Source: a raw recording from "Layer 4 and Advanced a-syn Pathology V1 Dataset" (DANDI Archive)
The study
The authors inject alpha-synuclein preformed fibrils, which seed Lewy-like aggregates, into mouse primary visual cortex (V1) and image neuronal calcium in vivo: in layer 4 at 3-6 months after injection, and in another mouse line at an advanced stage of pathology.

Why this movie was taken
It is one of many runs, visual stimulation or spontaneous, collected to follow V1 activity. Live Scnn1a-Cre:GCaMP8s mouse 1271, 4 months after injection; the file does not say whether fibrils or control. "DG" is read as drifting gratings; stimulus times are not stored. Two-photon imaging of GCaMP8s, targeted mainly to layer 4 excitatory neurons; it brightens when they fire and does not label aggregates. Left: fluorescence, fixed contrast. Right: same field, dF/F against each pixel's 30th percentile in this clip, 0% (black) to +83% (white); fine speckle is noise, embossed edges are tissue motion. Raw rate 10 Hz, 4 frames averaged, so 0.4 s per frame; 150 frames, 0-59.6 s, cut from raw frames 74-673 of 1500. Frames rigidly aligned and smoothed; bleaching not corrected. Spatial scale not recorded; the picture may be rotated or mirrored.

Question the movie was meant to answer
Which layer 4 neurons change in calcium signal during the visual stimulation run, when, and are any changes shared across cells?

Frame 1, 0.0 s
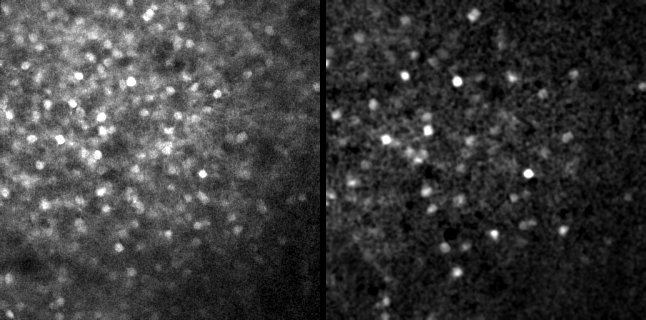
The cells here are mostly layer 4 excitatory neurons of mouse V1, the main cortical target of visual input from the thalamus. From other work, thalamic axons and recurrent layer 4 synapses depolarise these cells, local inhibition keeps their firing sparse, and many prefer particular grating orientations. Spikes open voltage-gated calcium channels; calcium then binds GCaMP8s and brightens the soma, with a decay that outlasts the spikes. The run asks which cells fire, when, and whether they fire together. Fibril-seeded alpha-synuclein could disturb that balance, but this animal's treatment is unknown and aggregates are not labelled. Positions given here (upper, lower, near or far lateral) are places in one imaging plane, not anatomical directions, because the picture may be rotated.

At the start, a scattered subset is already active: about eight somata are more than 50% above their surroundings and some 35 more than 20%, while most labelled cells sit nearer their own baseline. Several somata that are bright in raw fluorescence barely register in dF/F, so their brightness probably reflects high sensor expression or steady resting calcium. The neuropil is also about 10% above its resting level, so part of the rise may be shared across the tissue, without the whole population lighting up. The active cells may share a grating preference or be firing spontaneously; one frame without stimulus times cannot separate these. A soma-sized dark spot marks a cell below its usual level, perhaps one held quiet now.

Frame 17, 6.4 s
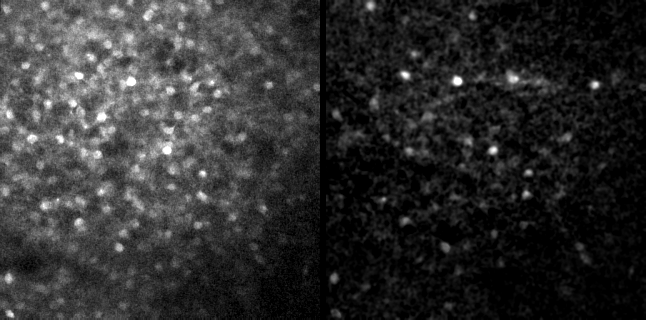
The layer 4 population quietens as a group while a few cells join. The number of clearly raised neurons (more than 20% above their surroundings) holds at 33-40 for the first 3 s and drops to about 20 by 6.4 s. Most of the strongest cells stay near their peak for about 4 s, then decline between 4 and 6 s. So long a plateau probably needs continued firing, because the sensor's half-decay in mouse brain is only about 200 ms [PMC10060165]. The loosely shared decline suggests that a common drive weakens, perhaps the end of a stimulus or a change in arousal. Two nearby upper cells dip together at about 5.2 s and are bright again by 6.4 s, suggesting renewed firing; two other early cells have dropped close to baseline.

Other cells join at different times: one peaks at 4.0-4.4 s and then fades, and a few others, including one central and one far lateral soma, become bright only around 6.0-6.4 s. Drifting gratings that recruit differently tuned cells could cause this turnover, as could spontaneous firing. The neuropil peaks at 5.6 s and falls to about 4% above rest by 6.4 s, which fits less network input, although a change in detected light could add to it.

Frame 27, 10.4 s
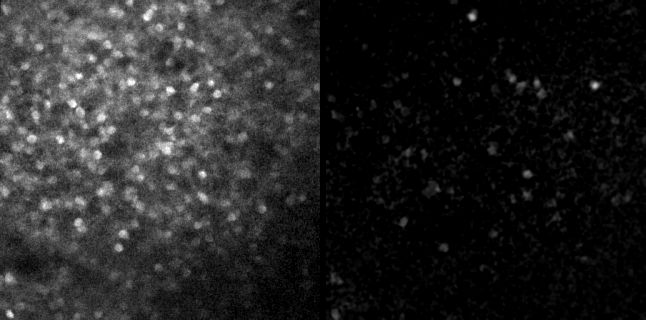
The layer 4 population becomes quieter still through staggered, cell-by-cell decay, from about 20 clearly raised neurons at 6.4 s to 6 at 10.4 s, with no shared burst. The two nearby upper cells stay near the top of the range until about 7.6 s, then both fall and are faint by 10.4 s, one sooner than the other. Their repeated similar timing suggests common input or similar tuning, though it does not show that they are connected. The central cell that was bright at 6.4 s fades more gradually.

Two cells that were active earlier fire again: one at the upper edge, which had dipped at 6.0-6.8 s, is strong from 7.2 to about 9 s, and a lower one that peaked near 4.4 s has a second bout at 8.4-9.2 s. These returns show that the same neurons can be driven more than once within a few seconds. The far lateral soma stays raised throughout, so it probably keeps firing. The offset peaks fit differently tuned cells or spontaneous activity.

By 10.4 s the neuropil is at its baseline and most somata are low, consistent with less network drive.

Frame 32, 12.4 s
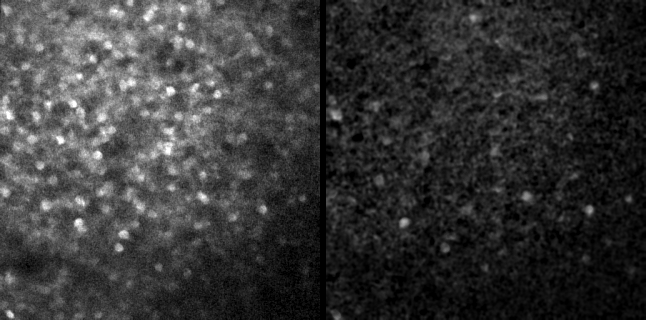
A small group of layer 4 neurons fires within about a second, ending the lull, which deepens slightly until 10.8 s. Clearly raised cells go from about 3 at 10.8 s to 10 at 12.0 s. By 11.6 s several scattered somata in the middle and lower field, plus one upper cell, have brightened by 20-40% over their surroundings; another lower, far lateral soma joins at 12.0 s, and one at the near lateral edge strengthens by 12.4 s. Several of these, including the lower soma that peaked at 4.4 and 8.4 s, were active in the first 10 s, so the group is partly a return. The roughly shared onset suggests common drive, perhaps a grating that suits these cells or a spontaneous fluctuation; most other somata do not join.

The responses outlast a brief burst: most lower cells, and the upper recruit more weakly, are still raised at 12.4 s, probably through continued firing. The long-active far lateral soma and the upper-edge cell keep fading.

The neuropil signal rises at 11.6 s, drops at 12.0 s and rises again at 12.4 s. The cells keep their own time courses through these steps, so the field-wide signal is not what drives the somatic changes seen here.

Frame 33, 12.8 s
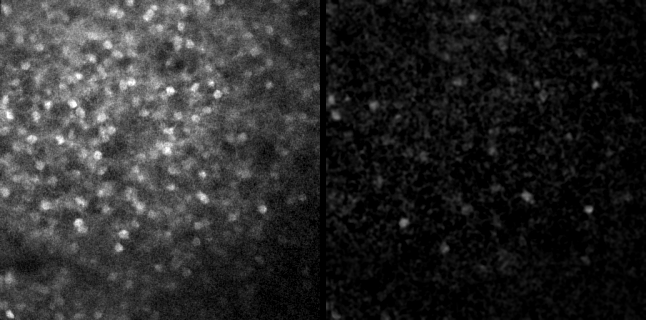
The small group of layer 4 neurons recruited around 11.2-12.0 s largely stays active while the signal around it collapses, so its calcium does not simply follow the background. Three lower and mid-field somata and the lower, far lateral one remain about 20-35% above their surroundings, some a little dimmer than at 12.0 s, as does the soma at the near lateral edge. Continued firing best explains their persistence, since the sensor halves within about 200 ms in mouse brain [PMC10060165], although slow calcium clearance could contribute; 0.4 s is too short to settle this.

The neuropil falls across the whole field in one step. The same labelled cells remain visible before and after, so refocusing is unlikely to be the main cause. A brief drop in shared synaptic input or a change in detected light could do it, and this movie cannot separate them.

A soma at the near lateral edge gains slightly, while the far lateral and upper-edge cells that were active earlier continue to fade. No population-wide burst appears.

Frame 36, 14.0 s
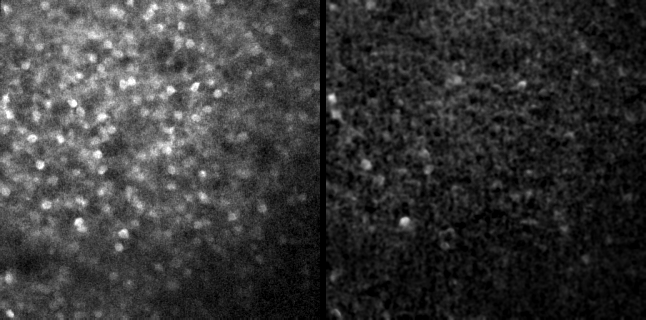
The active layer 4 set turns over again: most of the cells recruited around 11.2-12.0 s stop signalling while others take over. The mid-field recruit is weak by 13.2 s and the lower, far lateral one has faded by 13.6 s, so at 12.8 s their calcium was probably already clearing after firing had slowed. One lower soma instead stays bright to 14.0 s, and a cell at the near lateral edge strengthens to about 40% over its surroundings and holds there, which favours continued or renewed firing in both.

Two mid-field somata brighten together by 13.6 s. One, already rising at 13.2 s, then loses about half its signal within 0.4 s, as after a short burst, while the other is almost unchanged, suggesting longer firing. Their overlapping onset may reflect common drive, but the different durations suggest that each cell's own input or inhibition matters.

The neuropil rises across the field at 13.6-14.0 s, but ring-like edges and streaks at 14.0 s suggest tissue movement. The upper soma that appears then is therefore only a tentative recruit.

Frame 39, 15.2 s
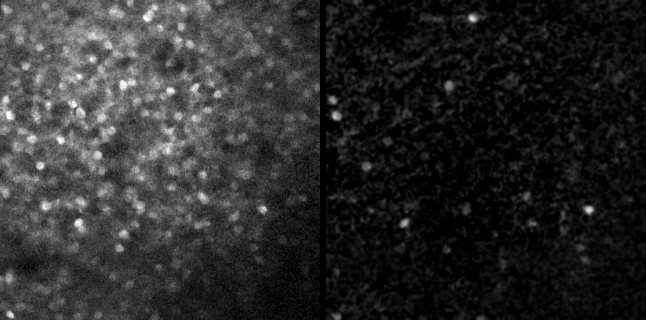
Two widely separated layer 4 neurons, one at the upper edge and one far lateral, increase their calcium signal together. Both are faint at 14.4 s, clear by 14.8 s and near the top of the range at 15.2 s. They rise while the surrounding neuropil falls, so renewed firing is more likely than a background change. They are probably the same two cells that faded around 12.4 s; a shared return suggests similar tuning or common input, but could be coincidence.

An upper soma also brightens at 14.4 s and stays raised, while its weaker neighbour fades by 15.2 s. At the near lateral edge, one of two active cells peaks at 14.8 s, and a mid-lower soma is bright only briefly then. The long-active lower soma persists but dims. The tentative upper recruit of 14.0 s is almost gone by 14.4 s, so it was brief or a motion effect.

The field-wide darkening could be weaker network input or refocusing; most somata remain near baseline.

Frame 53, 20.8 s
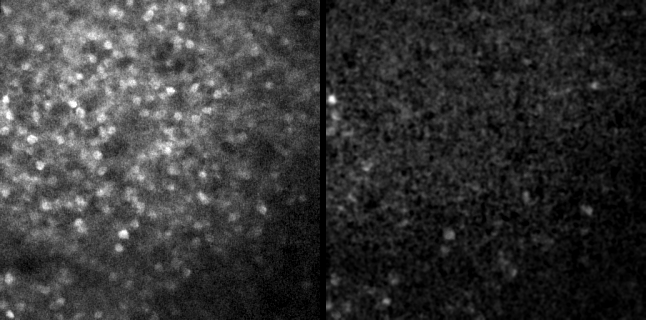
Layer 4 activity passes from one widely separated pair of neurons to another. The upper-edge and far lateral cells stay high to about 16.4 s, then decline over 2-3 s and are faint by 18.8 s. Their shared decay after a shared rise strengthens the case for similar tuning or common input. The upper soma active at 15.2 s fades by 16.0 s, and the long-active lower soma is nearly silent by 18.8 s.

Two other neurons then take over, not quite together: one near the bottom edge rises by 17.6 s and peaks at 18.4 s, and a lower-middle one follows at 18.0-18.4 s. The first declines slowly while the second holds to 20.0 s, so they overlap without sharing a time course. They hold as the neuropil falls to its lowest at 18.8 s, so firing is a better explanation than spillover from the background. A new grating or a spontaneous fluctuation could recruit them.

At the near lateral edge, a third cell is active from 18.4 s to 20.4 s, while one of the earlier two is strongest at 20.8 s. The diffuse neuropil rise then lacks matching somatic recruitment, so it does not mark a population burst.

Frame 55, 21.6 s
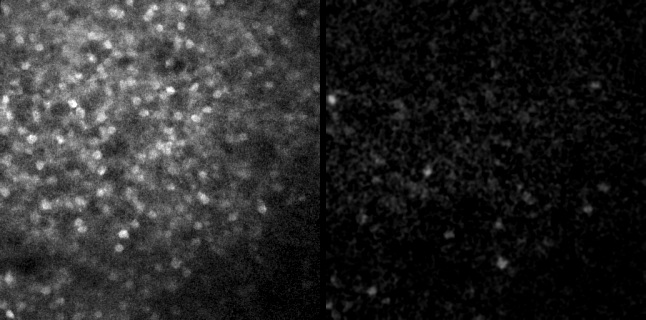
Two separate layer 4 neurons, one mid-field and one lower, gain calcium signal while their surroundings darken, so they are probably starting to fire. The mid-field soma, the same one that fired briefly at 13.6 s, is barely above background until 21.2 s and about 34% above its surroundings at 21.6 s; the lower one, only weakly raised at 21.2 s, reaches about 29%. Their near-shared onset could mean common drive, but one frame near peak cannot show whether they will sustain firing.

The strongest cell at the near lateral edge remains active but dims slightly, while its neighbour has faded by 21.2 s. A lower-middle soma declines over both steps, consistent with calcium clearance after firing slows.

The neuropil rise of 20.8 s disappears within 0.8 s, without any wave of somatic recruitment. The pattern of labelled cells stays the same through the step, so refocusing is unlikely to explain it; a brief change in shared input or in detected light remains possible. Because both new responses rise as the background falls, spillover cannot produce them.

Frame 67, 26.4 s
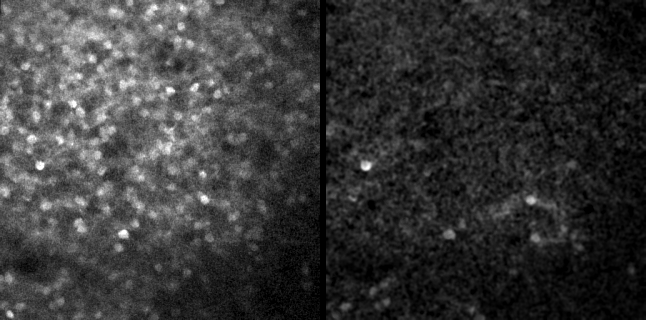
One layer 4 neuron on the near lateral side starts to fire strongly: about 11% above its surroundings at 25.6 s, it reaches 46% at 26.0 s and 56% at 26.4 s, also brightening clearly in raw fluorescence. A lower-middle neuron, active from 22.8 s to 24.4 s and then weak, returns at least as strongly by 26.4 s. Their late rises may reflect common drive, but their earlier timing differs.

The two neurons that appeared at 21.6 s are faint by 22.4 s, so they fired only briefly. The near lateral edge group weakens by 24.8 s. Meanwhile a lower soma is modestly raised from 24.4 s, and a small cluster near the bottom edge signals through most of the interval, consistent with repeated or sustained firing.

The neuropil is lowest at 22.8 s and jumps at 26.4 s. The raw somata keep their positions and shapes then, so tissue motion or refocusing is a poor explanation. At the same moment thin curved bands extend from the lower-middle neuron and from an active soma below it; leaving the cell bodies as they do, they are probably active dendrites or other neurites.

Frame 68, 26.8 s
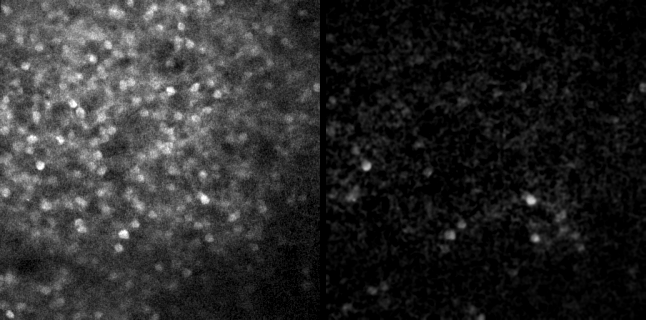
The firing neurons hold their calcium while the tissue around them darkens, which strengthens the case that the strong rises at 26.4 s were real activity. The near-lateral neuron stays bright in both fluorescence and dF/F, slightly below its peak (47% against 56% over its surroundings), as expected if its firing has slowed. The lower-middle neuron rises further, from 41% to 56%, so it is probably still firing. The soma below it strengthens too, and the lower soma persists with its small neighbour.

The neuropil falls across the field in one 0.4 s step, while the labelled cells stay in place and lose slightly, rather than gain, absolute contrast. That is not what sharpening by refocusing would do, so a change in shared input or in detected light is likelier. The curved bands beside the lower-middle neuron weaken to less than half but remain detectable along the same course. Fading in place fits calcium clearing from active neurites better than tissue motion, though one strong frame and its weaker trace cannot prove it. A faint mid-field soma becomes clearer, but is too weak to count as recruited.

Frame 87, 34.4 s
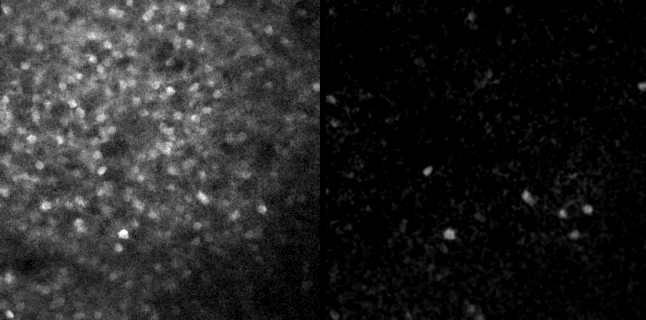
Several layer 4 neurons fire in repeated bouts while their neighbours come and go. The lower soma peaks at 28.0 s, is weak by 30.0-30.8 s and is strong again at 32.0 s; its small neighbour joins mainly the first bout. The mid-field soma, too weak to count at 26.8 s, is now clearly recruited: it peaks at 29.2-29.6 s, nearly fades by 32.0 s and peaks again at 33.6 s. Both times it is brightest after the lower soma, perhaps because sequential gratings or ongoing network activity favour different cells, but two cycles are too few to show a fixed order.

The near-lateral neuron also fires again rather than simply decaying: it falls to 22% over its surroundings at 27.6 s, rebounds to about 50% at 28.4 s and 45% at 30.0 s, and is nearly silent by 33.2 s. The lower-middle neuron drops out by 28.0 s and partly recovers at 34.4 s, when the far lateral soma that fired at 15-16 s returns in both fluorescence and dF/F. A cell near it stays raised from 27.2 s and peaks at 31.2-31.6 s.

The neuropil rises and falls again at 33.2 s without matching somatic recruitment, so these field-wide steps do not mark population bursts.

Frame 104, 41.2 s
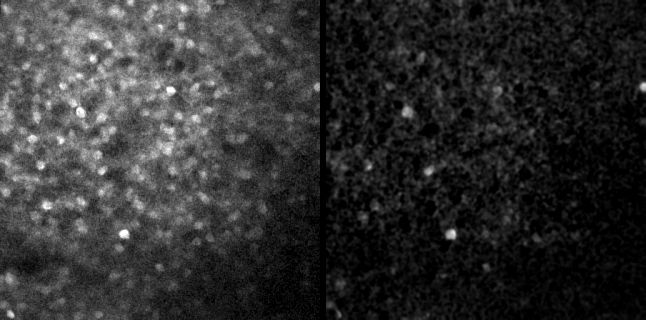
The active layer 4 set thins to almost nothing, then a partly new group fires as the surrounding neuropil brightens. The lower-middle neuron fades by 35.6 s and the two lower, far lateral somata over 36-37.6 s; at 38.8 s only the mid-field soma is weakly raised, consistent with reduced drive.

The mid-field soma had fired again at 37.2-37.6 s, while the lower soma was only moderate. The lower soma recovers by 40.0 s and is strong at 40.4-41.2 s, when the mid-field soma returns too. This weakens the earlier hint that the mid-field cell follows the lower one.

By 41.2 s an upper-mid neuron is rising and a neuron at the far lateral edge is strong in dF/F, and the upper-mid one also stands out in raw fluorescence, so both are probably firing. The far-edge cell had also been active around 27-31 s, so it too returns. The neuropil rise, greatest in the upper and middle field, could reflect synaptic input, but tissue movement is increasing at this point and may contribute. Soma-sized dark gaps mark cells below their usual level, so many are not recruited.

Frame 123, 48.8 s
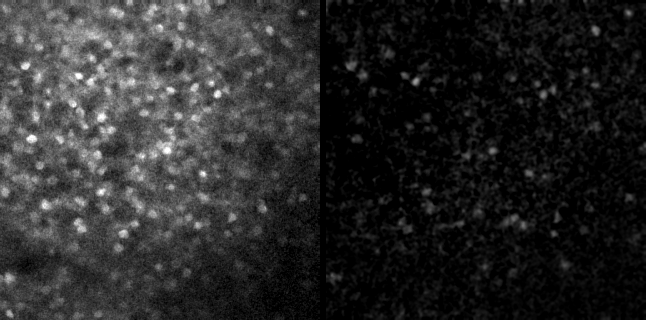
Layer 4 activity broadens into two overlapping waves of scattered recruitment, then subsides, still without engaging the whole population. The upper-mid neuron first peaks at 42.4 s as the neuropil darkens, confirming that its rise at 41.2 s was probably firing; it, the lower soma and the mid-field soma then fade by about 44 s.

By 43.6 s many other somata are raised. Two widely separated ones, near-lateral and far lateral in the upper field, are strongest at 44.8 s, then diverge: the near-lateral one largely fades by 46.4 s while the other declines more gradually. At 46.4 s a different upper-mid neuron, a near-lateral one and an adjacent lower pair dominate. The overlapping timing suggests shared drive, perhaps successive gratings or a spontaneous fluctuation.

A central soma raised at 43.6 s weakens and returns at 47.6 s, suggesting renewed firing. By 48.8 s only modest signals remain, consistent with calcium clearance. Streaks at 43.6 and 46.4 s indicate motion, so the number of weakly recruited cells is uncertain.

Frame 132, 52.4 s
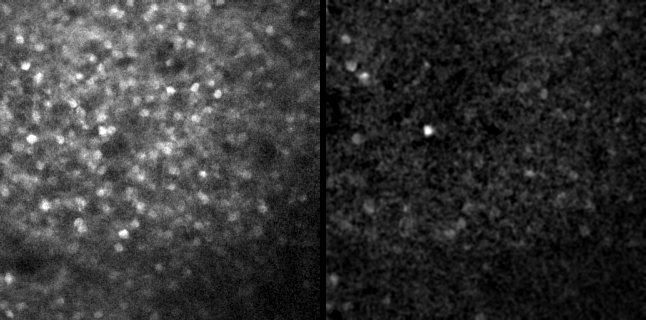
One layer 4 neuron fires strongly out of a near-silent population. Almost no soma is clearly above its surroundings by 50.0 s, consistent with calcium clearance and weak drive. A mid-field soma on the near-lateral side, distinct from the mid-field cell of 29-42 s, is only faint at 50.4 s, then jumps to about 70% over its surroundings by 50.8 s and the top of the dF/F range by 51.2 s, also brightening in raw fluorescence. It stays there at 52.0 s and dims only slightly by 52.4 s. So long a plateau suggests continued firing, given the sensor's half-decay of about 200 ms in mouse brain [PMC10060165], although display saturation hides its true peak. Faint extensions beside it may be proximal dendrites, or blur from motion.

A few lower somata, including an adjacent pair, rise modestly by 51.2 s and weaken by 52.4 s, while a near-lateral upper cluster strengthens gradually, one cell most at 52.4 s. These differing time courses suggest partly separate inputs rather than one shared burst.

The neuropil brightens across the field at 52.4 s while the labelled cells keep their contrast, so refocusing is unlikely; shared input or a change in detected light could each cause it.

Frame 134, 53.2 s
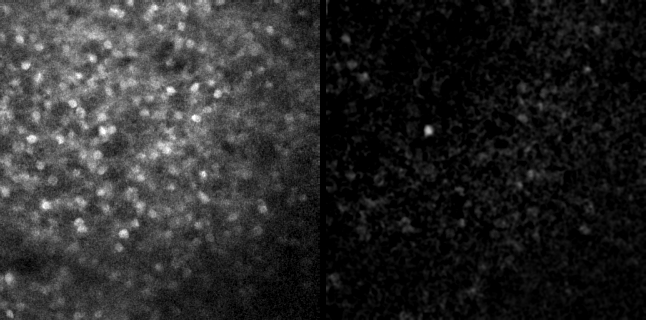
The strongly firing mid-field neuron begins to lose calcium while most of the population falls back to baseline. After about 2 s near the top of the dF/F range, it dims slightly by 52.8 s and more clearly by 53.2 s, yet remains the dominant signal. Its decline, about a quarter in 0.8 s, is much slower than the sensor's half-decay of about 200 ms in mouse brain [PMC10060165]. Firing has therefore probably tapered rather than stopped, unless a large calcium load clears slowly from the soma.

The near-lateral upper cluster weakens sooner: its brightest cell at 52.4 s is still clear at 52.8 s but has halved by 53.2 s, as after a short burst. A soma below the cluster nearly disappears by 52.8 s, and the adjacent lower pair fades too, so these cells do not share the mid-field neuron's time course.

The neuropil darkens across the field over both steps. Weaker synaptic input could contribute, as could a change in detected light; the somatic fading survives subtraction of each cell's surroundings, so it is not just this background change. No new strong recruit appears.

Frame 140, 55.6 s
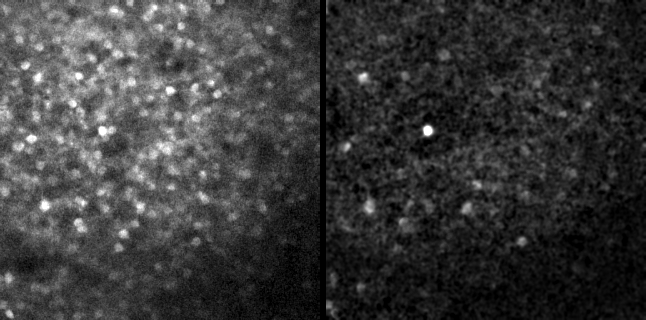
The dominant mid-field neuron fires a second bout. Its calcium keeps falling to 54.0 s, then jumps to the top of the dF/F range by 54.4 s and stays there to 55.6 s, with a matching rise in raw fluorescence. The surrounding neuropil is still dark at 54.4 s, so renewed spiking explains the jump better than background or spillover. The plateau suggests continued firing, although display saturation hides any early decay. The low point at 54.0 s coincides with a field-wide minimum, so refocusing may deepen it.

Other cells join more slowly. Two near-lateral upper somata strengthen from 54.4 s, then diverge: one is strongest at 55.6 s while the other fades. Several scattered lower somata emerge by 55.2 s, and some strengthen. This staggered recruitment could reflect rising shared drive, from a grating or spontaneous activity, with each cell responding differently. The neuropil brightens over the same period, which fits more synaptic input, but a focus shift could also contribute, leaving the weaker recruits uncertain.

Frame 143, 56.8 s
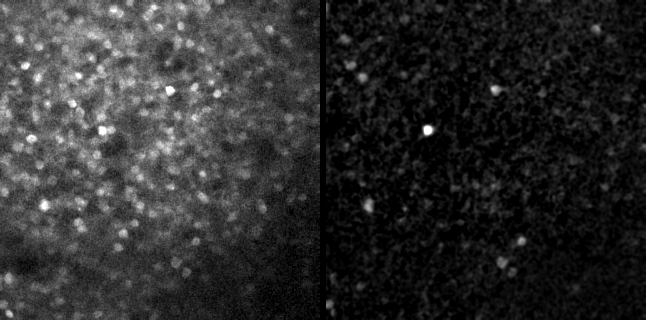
The dominant mid-field neuron keeps its calcium high while a second upper-mid neuron fires, so strong activity is now shared by two separate cells. The mid-field soma stays at the top of the dF/F range to 56.8 s, which makes its second bout at least as long as the first and favours continued spiking. The upper-mid soma, barely raised at 55.6 s, rises by 56.0 s, peaks at 56.4 s with a matching rise in raw fluorescence, then dims, as after a short burst. The thin extension beside it persists for about two frames, so it is probably a proximal dendrite, though motion could draw it out.

A far lateral upper soma joins by 56.4 s, while the strongest near-lateral upper soma weakens and two neighbours emerge. The scattered mid-lower recruits mostly fade, but one lower soma strengthens to 56.4 s.

Two adjacent lower somata appear only at 56.8 s, sharpening in raw fluorescence as the neuropil darkens; they may have fired together or simply come into focus.

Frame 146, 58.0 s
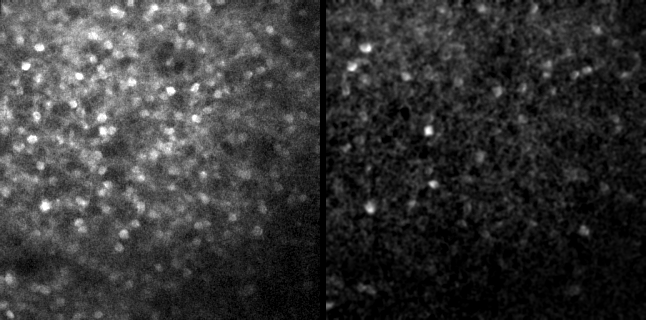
The dominant mid-field neuron starts to lose calcium while more layer 4 cells fire, so activity passes on and spreads without a population-wide burst. Its soma shrinks and dims gradually from 57.2 s but is still strong at 58.0 s; a fall this slow suggests that firing is tapering rather than over. The upper-mid neuron fades over about 0.8 s, supporting a short burst.

Near-lateral upper cells take over: one strengthens from 57.6 s, and a neighbour with almost no signal then is bright at 58.0 s in both fluorescence and dF/F. A central-lower soma also appears at 58.0 s. A lower near-lateral soma dips at 57.2 s and returns to above 50% over its surroundings at 58.0 s, a second bout. This near-shared onset suggests common drive, from a grating or a spontaneous fluctuation.

The adjacent lower pair fades by 57.6 s, leaving brief firing or movement possible. The neuropil brightens at 57.2 s and stays raised, mostly in the upper field, which fits more synaptic input. A soma-sized dark spot from 57.6 s marks the upper-mid neuron that fired at 42 s, now below its usual level, so being quiet while others fire may reflect its tuning or inhibition.

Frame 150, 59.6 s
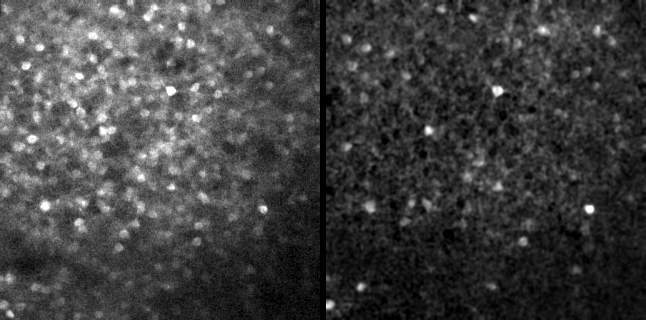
Layer 4 activity broadens to the end of the clip, led by two widely separated neurons, one upper-mid and one lower and far lateral. The far lateral soma is faint at 58.8 s and reaches the top of the dF/F range by 59.2 s; the upper-mid cell, the one that fired at 56.4 s, rises by 59.2 s and is strongest at 59.6 s. Both also brighten in raw fluorescence, so firing is likely. Their close timing could mean common drive, from a grating or a spontaneous fluctuation.

Others join: the upper-edge cell that was strong in the opening seconds returns at 59.2 s, and several lower and edge somata strengthen. Clearly raised cells go from 16 at 58.0 s to 24 at 59.6 s, the most since about 5 s. Of the previous set, the central-lower soma is gone by 59.2 s and one near-lateral upper cell drops by 58.8 s, but its neighbour and a lower near-lateral soma stay near 35-45%. The dominant mid-field neuron holds nearly constant, so it is probably still firing.

The neuropil brightens from 58.8 s along with this recruitment, which fits shared synaptic input, although a change in detected light could add to it. Most labelled cells still do not join.

